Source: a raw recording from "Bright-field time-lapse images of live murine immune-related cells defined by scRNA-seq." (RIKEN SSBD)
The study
The depositors filmed single live mouse cells without labels, then isolated each with an automated cell picker and profiled it by single-cell RNA sequencing, which gave its type. One set covers three cell lines (T cell, leukemia, hematopoietic progenitor), apparently imaged as a mixture (inferred from the file name); another covers primary blood CD4+ T, CD8+ T and B cells.

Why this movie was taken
It is one of many recordings in a collection that pairs label-free movies with sequencing-defined cell types; it was not chosen for a particular event. This cell was assigned to the hematopoietic progenitor line. No treatment, stimulus or control is recorded; medium, temperature and substrate are unknown. Single-panel greyscale bright field, one focal plane, 20x objective, 30 frames 1 min apart (0 to 29 min). Brightness is optical contrast and depends on focus; there is no reporter. The field is a 32 x 32 µm crop, enlarged 4x (0.08 µm per pixel as shown), with fixed contrast and no frame averaging. It appears re-centred on the cell in each frame (inferred), so travel across the dish cannot be judged. No scale bar or clock is printed.

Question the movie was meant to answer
What do the shape, outline and internal texture of this cell look like over 29 min, and do they change?

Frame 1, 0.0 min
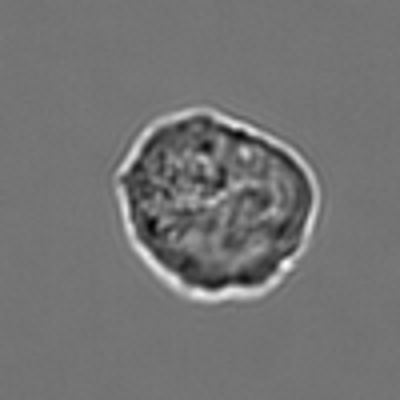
The system is a single live mouse cell, later assigned by its transcriptome to a hematopoietic progenitor line. Such cells typically grow in suspension or adhere weakly, with a large nucleus in relatively little cytoplasm. Beneath the membrane, a contractile actin-myosin cortex sets the outline: even tension rounds the cell, while local weakening or actin polymerization lets blebs or ruffles form. Mitochondria, vesicles and other organelles refract light differently from the cytosol and provide the internal texture without any label. The recording asks whether outline and texture hold steady or remodel over 29 minutes in a cell with no recorded stimulus.

At the start the cell is intact and unpolarized, roughly 15-16 µm across, with a continuous boundary and no lamellipodium or uropod. Its cortex is not uniformly taut, because the rounded outline carries a small pointed corner, shallow scallops and one bright bump, perhaps a small bleb or membrane fold. The interior is asymmetric: coarse granules crowd one side, probably an organelle-rich cytoplasm, while the other side is smoother, with a curved line between them. That smoother region may be the nucleus and the line part of its envelope, but one focal plane without a DNA marker cannot establish this. Nothing here suggests division or death.

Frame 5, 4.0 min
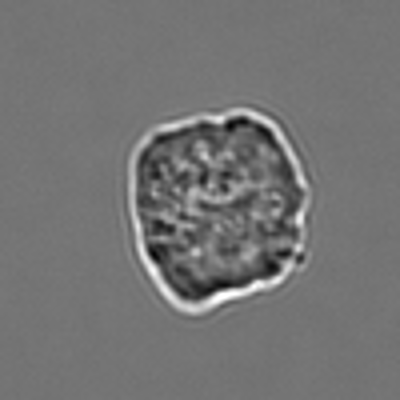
The cell's cortex is remodelling continually, at a pace of a minute or less, without committing to a direction. The starting corner flattens, a notch deepens in the base about a quarter-turn away at 1 min, and by 2 min that margin bulges between two shoulders. The bulge blends into a rounder outline at 3 min, then the cell becomes more angular, about 14.5 by 16.5 µm, with a scalloped flank and a tiny dark-centred projection. Such turnover probably reflects local shifts in actomyosin tension and membrane attachment, with shallow bulges forming and retracting; the projection may be a small bleb or adhering debris. The cell also appears to turn about 10-15° counterclockwise between 1 and 2 min, but the new bulge did not follow that turn, so rolling does not explain it. Similar overall size and an unbroken boundary argue against marked swelling or lysis.

The interior changes more gradually than the outline. The fine texture differs in each frame, yet the coarse granule pattern largely carries over from minute to minute until 3-4 min, when it changes more. Granules spread into the formerly smoother region, so the proposed nuclear position is less secure. A curved line is visible again at 4 min, but need not be the same structure. Organelle motion, rolling or a focus shift could each contribute.

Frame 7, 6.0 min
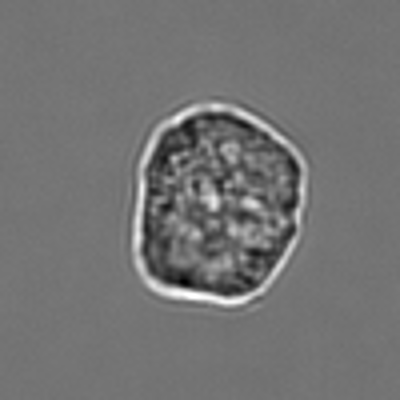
The cell turns as a whole, about 30° clockwise between 5 and 6 min, so much of the apparent reshaping is one outline seen from a new angle. The granule pattern matches far better after such a turn than without it. The pointed end therefore did not simply broaden: it was carried round to become one corner of a flatter base, and the irregular flank beside it became that base. No front or rear is marked, and an unattached cell nudged by fluid or by its own deformations could turn this way.

The cortex still deforms during the turn. The scalloped margin smooths and a small notch remains on the flank, as recovering cortical tension would produce. The cell is slightly narrower, about 13.5-14 µm by 16.5-17 µm, with an intact boundary. The tiny projection fades but is still present at 5 min. At 6 min only a faint kink marks the rim where the turn would have carried it, so it may have left focus rather than retracted.

The curved line at 4 min is replaced within a minute by a bright patch beside a dark spot, then by separate central patches. That makes a stably placed nuclear envelope a poor explanation for the line; shifting organelles or a changing optical section are more likely.

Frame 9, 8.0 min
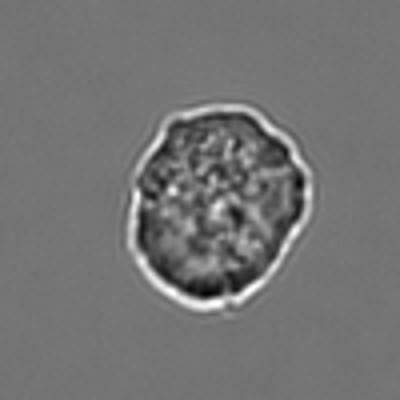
The cell's cortex continues to yield and recover locally while the cell turns slowly, another 15° or so clockwise over two minutes, with no stable front or rear. At 7 min the notched flank from 6 min has rounded outward and the flat base has curved, while the opposite flank forms a small ledge. The ledge is gone by 8 min, and new shoulders appear at the other end. So slow a turn cannot account for all of these changes, and their minute-scale turnover fits shallow blebs or folds resorbed as actomyosin re-forms. The cell's projected area stays nearly constant, so it is changing shape rather than swelling.

A narrow break in the bright rim at the base persists through both frames, with a faint tag outside it at 8 min. It moves round the margin with the granules and lies close to where the earlier turn would have carried the 4-5 min projection. One lasting attached particle or thin projection, overlying an intact margin, is therefore likelier than a rupture or a succession of new blebs.

Beneath the bulged flank, thin lines now border a smoother, granule-poor pocket. This could be cytosol that filled a bleb ahead of the organelles, or a nuclear lobe or vacuole entering focus.

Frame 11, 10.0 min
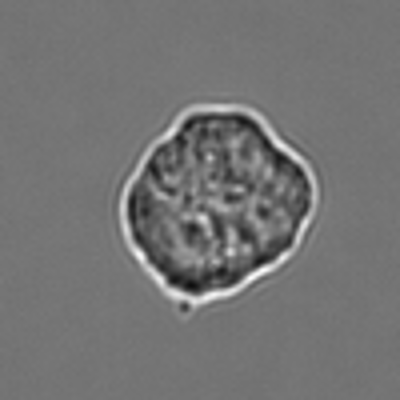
The cell's cortex relaxes and tightens in several places at once, turning the oval cell into a broad, lobed one without setting up a front or rear. At 9 min one flank is stepped. By 10 min both flanks bulge outward and a blunt lobe stands between shallow concavities, opposite a base that has drawn into a corner. The cell widens to about 16 µm, but its projected area does not increase, so redistribution of the outline fits better than spreading or flattening. The cell also turns about 15° clockwise between 9 and 10 min, which contributes to the new profile; the boundary stays closed.

The break in the basal rim shrinks to a small step at 9 min, supporting a fold or overlying tag rather than rupture. At 10 min a tiny dark-centred projection stands out at the basal corner. Its new position matches the turn of the cell, so it is probably the 8 min tag, and perhaps the 4 min projection, coming back into focus. An attached particle or lasting projection now seems likelier than a new bleb.

The granule-poor pocket loses its borders by 9 min and looks granular at 10 min. Organelles re-entering a former bleb would fit, as would a changed optical section; a fixed nuclear lobe now seems less likely.

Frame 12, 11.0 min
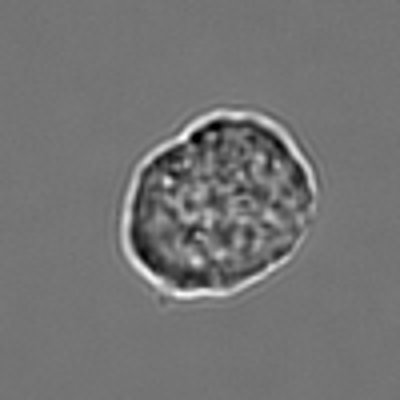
The cell trades its broad lobes for an oblique oval within a minute, while turning about another 15° clockwise. One concavity beside the blunt lobe fills out into a smooth convex flank, while the one opposite narrows to a sharp notch with two very dark spots just inside it. Recovering cortical tension on one side, with a membrane fold or local constriction left at the notch, would explain this, with the turn contributing to the new profile. The basal corner flattens. The cell is not rounder than before: its long axis is now about 1.2 times its short axis, against 1.1 at 10 min. Its area hardly changes, so the lobes were not the start of sustained spreading.

The projection at the base fades to a faint trace farther along the margin by the same angle as the cell's turn. That favours one attached structure drifting out of focus over a bleb that retracted.

On the flank away from the notch, the bright rim becomes thin and uneven, and granular texture reaches the edge. A small fold, a bleb or a tilted, thin margin is likelier than rupture, because the cell keeps its size and internal contrast. Granules are now more evenly scattered, and no nuclear outline can be identified.

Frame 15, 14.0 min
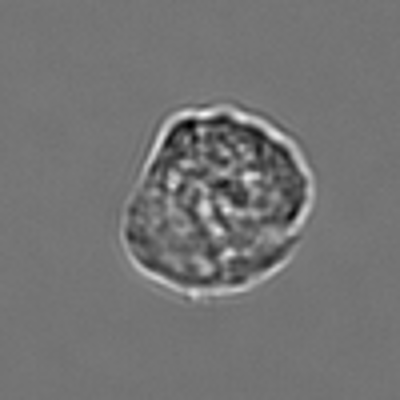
The cell's cortex keeps shifting where it yields, and the weak-looking margin from 11 min recovers without lasting damage. That flank straightens at 12 min, with a narrow gap in its rim toward the base, then rounds out under a continuous edge by 13 min. This strengthens the case for a transient fold, bleb or tilted margin over rupture. The sharp notch opposite opens into an oblique flank at 12 min and a shallow concavity at 13 min, as local constriction easing would produce; the cell barely turns meanwhile, so rolling in the plane explains little of it.

The largest change comes between 13 and 14 min. A new shoulder forms above a straight-to-concave flank, whose rim thins lower down. Beneath that thin margin the cytoplasm becomes a broad granule-poor sector, with granules crowded into the rest of the cell. Organelles excluded from a newly yielding region would fit, as would a change of optical section. Across the cell, the rim overlaps a low bulge with its own smooth patch, probably a shallow bleb or fold. Elongated bands replace scattered granules centrally; they could be aligned organelles, surface folds or a new optical section. The projection reappears as a bright bead on the basal margin, so it has probably persisted. The cell has neither swollen nor polarized.

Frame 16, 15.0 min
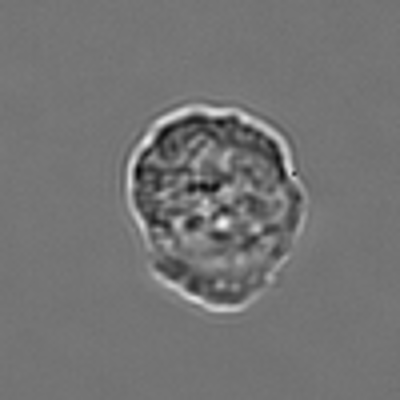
The cell turns as a whole, roughly 40-45° counterclockwise, while its cortex keeps deforming. The step where the rim overlaps the low bulge, the shallow concavity across from it and the small bright tag at the margin all sit farther round the edge by similar angles, and the granule pattern fits the same turn. Independent blebs would hardly shift in step. This reverses the clockwise drift of the earlier minutes, so the cell is rocking rather than spinning steadily; the movie does not show whether fluid or its own deformation drives it.

Rotation alone does not explain everything. The cell becomes modestly longer and narrower, its long axis going from about 1.1 to 1.2 times its short axis, with a blunt lobe beside a faint, straightened margin. Local yielding of the cortex or a tilt could produce this. The granule-poor sector turns with the cell and now fills the basal end, which makes a passing focus effect less likely. The low bulge also keeps a smooth strip under a thin rim, fitting a bleb or fold that lasts at least a minute. The central bands give way to a row of dark spots, so organelles moved or the optical section changed. The cell shows no collapse or stable front.

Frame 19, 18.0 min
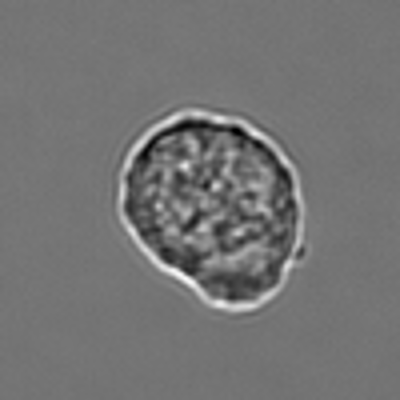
The cell's cortex firms up along the thin flank, then the basal end next to it draws out into a broad lobe. At 16 min the rim no longer overlaps the bulge but still stops abruptly, granules reach a faint margin below it, and a notch cuts in beside the base. By 17 min a closed rim surrounds an angular shoulder, and a straight edge runs down to a pointed corner. One minute later the cell has turned some 20° counterclockwise, the shoulder is rounded, and the corner has become a blunt lobe beneath an oblique, slightly concave flank. Contraction at the lobe's neck, or local yielding at its tip, could produce this, as could a tilt. A lobe one minute old is not evidence of a uropod.

The lobe looks smoother than the granular body, but this end was already granule-poor at 15-17 min. The lobe therefore seems to form from a region that organelles had already left, rather than by fresh cytosol outrunning them.

The tag persists near the notch, becomes dark-centred at 17 min and lies farther from the tip at 18 min, having moved round with the cell. A lasting attached particle or projection remains likelier than repeated new blebs.

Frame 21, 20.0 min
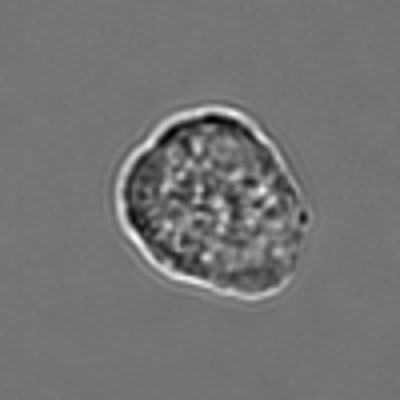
The cell absorbs its young lobe back into the body within two minutes, strengthening the case against a uropod. At 19 min the lobe's tip flattens and its concave neck straightens. By 20 min neck and lobe form one gently curved flank, and the cell is less elongated, about 16.5 by 14 µm. Relaxation of the contracted neck, or cortical recovery at the tip, would explain this. Granules now lie in part of the former lobe, but a narrower smooth strip remains at its end, so the granule-poor region outlasts the protrusion itself.

The lobe and the dark-centred tag both shift counterclockwise by roughly 10-20°, mostly between 19 and 20 min and in step with the granules, so modest rolling contributes. The tag's persistence supports an attached particle or lasting projection.

Meanwhile, the rim between tag and lobe thins at 19 min and is largely lost by 20 min. A tilted or thin margin, or a fresh bleb, remains likelier than rupture, because the cell keeps its size and internal contrast. On the opposite shoulder, a new shallow notch shows the cortex still deforming locally.

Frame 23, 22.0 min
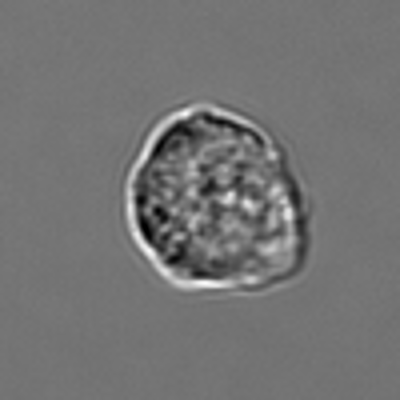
The cell keeps a closed boundary along the flank that lost its rim, so rupture is now a still poorer explanation. At 21 min this flank is faint and crossed by thin, roughly parallel lines, as if the membrane were folded or the margin seen obliquely. By 22 min a continuous edge has returned with reversed contrast, dark outside a bright inner line. That reversal suggests the margin lies at a different height from the rest of the rim, through tilt or local lifting, although a thin, flattened bleb is possible.

The remnant of the lobe becomes a blunt corner beside a flattened base, and the opposite shoulder's notch smooths out before a shallow concavity reappears. A small peak also forms at the far end by 22 min. Local cortical tension is probably still shifting, with rolling contributing. The tag is no longer distinct; it may have left focus or merged with the edge.

Dark granules gather beneath the well-defined flank, through organelle movement or the same tilt. At about 15 µm across, the cell shows no swelling or stable polarity.

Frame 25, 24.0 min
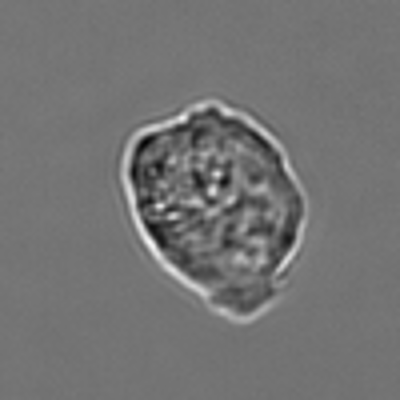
The cell has pushed out a smooth, blunt lobe at its basal corner, the clearest bleb-like protrusion so far. At 23 min the margin there is ragged and poorly defined; a minute later a lobe about 5 µm wide at its neck extends the cell to about 17.5-18 µm, while its width stays near 13.5 µm. Local weakening or detachment of the cortex, with pressure driving cytosol outward, would explain the speed. The lobe rises from the same end that carried the 18 min lobe and has stayed relatively granule-poor since, so organelles may simply have been absent there beforehand. The adjoining flank's bright rim stops abruptly at the neck, beside a faint tag, as a fold or bleb shoulder might. Tilt could have exaggerated the change.

The cell probably also turns about 20° clockwise: one shoulder and the granule pattern shift together, though the match is modest. That flank still has reversed contrast at 23 min but an ordinary bright rim by 24 min, favouring a change in margin height over lasting damage. At the opposite end, the small peak smooths out and then a peak returns beside a concavity, so the cortex is deforming there too. The dark granules beneath the other flank give way to mixed texture, by organelle movement or rolling. One frame cannot tell a transient bleb from the start of polarity.

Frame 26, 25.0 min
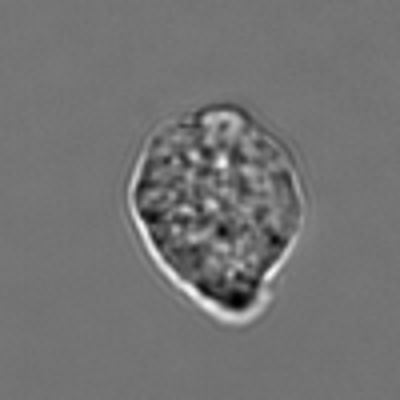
The cell keeps its basal lobe for at least a minute, while its two ends now appear to lie at different heights. The lobe merges smoothly with one flank and meets the other at a notch with a small hooked edge, so the abrupt rim ending at 24 min was probably a fold or bleb shoulder. The lobe's rim has thickened around a very dark interior, whereas the opposite end has lost its small peak and gained a rounded cap about 4 µm wide, with reversed contrast (dark edge, bright interior). Opposite optical changes at the two ends suggest that the cell tilted along its long axis. A fresh bleb could also form the cap, and cortex re-forming in the lobe could contribute to its sharper rim.

Fine granules replace the aligned lines inside, through organelle movement or the same tilt. Length stays near 17.5 µm and the boundary is closed. An elongated shape with a persistent lobe is compatible with early polarity, but tilt makes that a weak inference.

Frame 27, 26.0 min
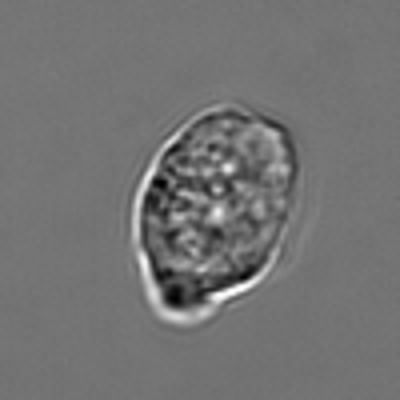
The cell now turns as one body, about 35° clockwise, the largest clockwise step of the recording so far, carrying its lobe and cap with it. Lobe, notch, cap and perhaps a dark granule cluster beneath the flank all shift by similar angles, and the internal pattern fits the same turn. Rotation explains this better than one lobe collapsing while another forms. It also means the lobe has probably lasted two minutes. Typical blebs expand for about 10-30 s and retract over 1-2 min [PMC4632591], so this one is at the slow end.

The cortex still deforms during the turn. The cell narrows to about 13 µm while staying near 17.5 µm long, and the flank across from the notch becomes slightly concave, giving the lobe a neck on both sides. Contraction there is possible, though tilt could contribute. The reversed-contrast cap spreads down the adjoining flank, favouring a wider height difference over a discrete bleb. The lobe keeps its dark interior, while coarse granules remain mostly in the body. A uropod-like rear remains possible, but without a visible front or known travel, polarity is unproven.

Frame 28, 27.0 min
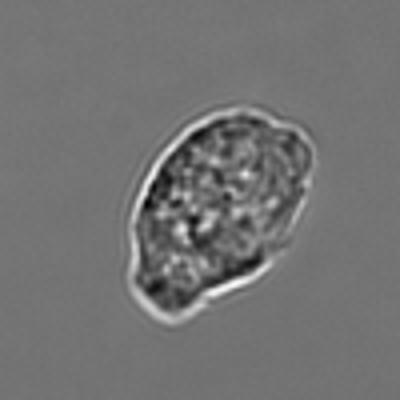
The cell keeps its basal lobe for a third minute while granules move toward it, so it looks less like an organelle-free bleb. Its very dark interior shrinks to a smaller patch beside one flank, and a ring-like granule cluster now lies at the neck. Organelles following cytosol into a protrusion with a recovering cortex would fit, although a focus change could also lighten the interior. The flank across from the notch becomes more concave, perhaps through contraction, while the notch softens to a small step.

The opposite end loses its reversed contrast and gains an ordinary rim, now bearing a low shoulder above curved lines. Its margin probably returned to a height nearer the rest; the lines may be membrane folds. Lower on that side, the rim thins and stops abruptly, resembling earlier transient breaks.

Turning slows: lobe and notch shift only about 10° clockwise. The cell lengthens further, to about 18.5-19 µm with its width near 12-13 µm, so its long axis is now about 1.6 times its short one. Part of that gain may be the far end coming level with the focal plane. No lamellipodium marks a front, leaving polarity unproven.

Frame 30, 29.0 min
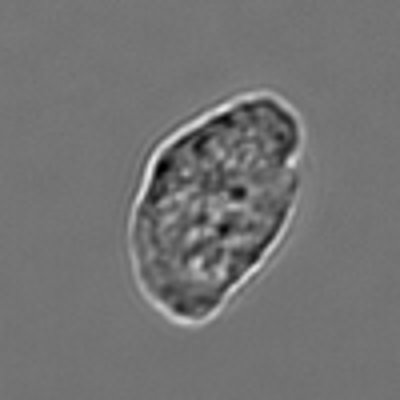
The cell absorbs its basal lobe by widening it into the body, then ends the recording at its most elongated, still remodelling. At 28 min the lobe's notched side has smoothed, bright granules fill its base, and the opposite concavity lies about 5 µm farther up the flank. Cytosol and organelles pushing past a relaxing neck would explain this, though rolling could reposition the concavity. By 29 min the cell has swung back about 15° counterclockwise, that dip is shallower, and the base has narrowed again to a granule-poor tip beside a new, slight concavity. The lobe lasted longer than a typical bleb but was not maintained as a necked rear, so a slow bleb remains likelier than an established uropod.

At the far end, a faint step at 28 min becomes a sharp notch with a bright bead above a thin-rimmed margin, probably another fold or bleb shoulder.

Over 29 minutes the cell changed from about 16 by 14 µm to about 19 by 12 µm, with nearly the same projected area at start and end and no visible division or lysis. Its outline and fine texture rearranged within minutes, partly because it rocked back and forth, and changing focus and tilt prevent a firm claim of polarity or nuclear position.

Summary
A hematopoietic progenitor cell holds its shape through membrane attachment and tension in its actomyosin cortex. Local yielding can admit cytosol into a bulge before the cortex recovers. That mechanism is inferred from other work (blebs typically expand in 10-30 s and retract over 1-2 min [PMC4632591]), since actin, myosin and pressure are not visible here.

The cell began roughly round (0 min, about 16 by 14 µm) and its outline changed from minute to minute. It also rocked: clockwise by roughly 75-90° from 4 to 13 min, with the largest step at 5-6 min, back counterclockwise by about 100° from 13 to 20 min, and clockwise again from about 23 to 27 min. The cell was broadly lobed at 10 min and an oblique oval by 11 min. From 14 min one sector was granule-poor and turned with the cell. A lobe formed there at 18 min and was absorbed by 20 min. A second appeared at 24 min, turned with the cell at 25-26 min, began to admit granules at 27 min and had widened into the body by 28 min. The cell ended elongated, about 19 by 12 µm. Its projected area was about the same at the end as at the start. Division, lysis and a stable front were not seen.

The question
The movie answers this partly. It clearly shows that outline and texture change. The cell goes from rounded with a small corner (0 min), through lobed (10 min) and single-lobed (18 and 24 min), to elongated (29 min). Its margin stays broadly closed, although the rim repeatedly thins, breaks or reverses contrast (20-22 min). The fine texture changes every minute, but the coarse granule pattern often carries over once the cell's turning is allowed for. Part of the apparent remodelling is therefore rotation. The curved line and smooth region at 0 min did not persist, so they cannot be taken as a nucleus.

The causes are less clear. Turning in the plane can be followed, but one focal plane cannot separate cortical deformation and organelle movement from tilt or rolling out of plane, and re-centring hides migration. The movie does not show what drives the rocking. One unstimulated cell also cannot define its type.

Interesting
1. Two lobes (18 and 24 min) rose from the same granule-poor end, which stayed smoother than most of the cell between them. Allowing for the turning, their positions on the cell agree roughly, so a recurrently weak or organelle-free cortical site is plausible; my confidence is moderate, because the turn at 23-24 min is less certain. Among other progenitor cells in the collection, one formed a lobe that came and went over about five minutes, and another carried a necked knob for more than 20 min. Live actin, membrane and organelle markers in 3D, with and without myosin II inhibition, would test this.

2. The cell grew more elongated from 24 to 29 min, its long axis reaching about 1.6 times the short one. This could be early polarization, although tilt could mimic it; my confidence is low. Longer, uncropped volumetric imaging with front and rear markers would show whether it persists and predicts migration.

3. A small tag or rim break can be followed, with faint gaps, from 4 to 20 min. It moves clockwise and then back in step with the granules, so I am fairly confident it is one lasting structure riding on the cell. Whether it is an attached particle, a vesicle or a thin projection remains open. A membrane dye with faster z-stacks could show continuity with the cell.

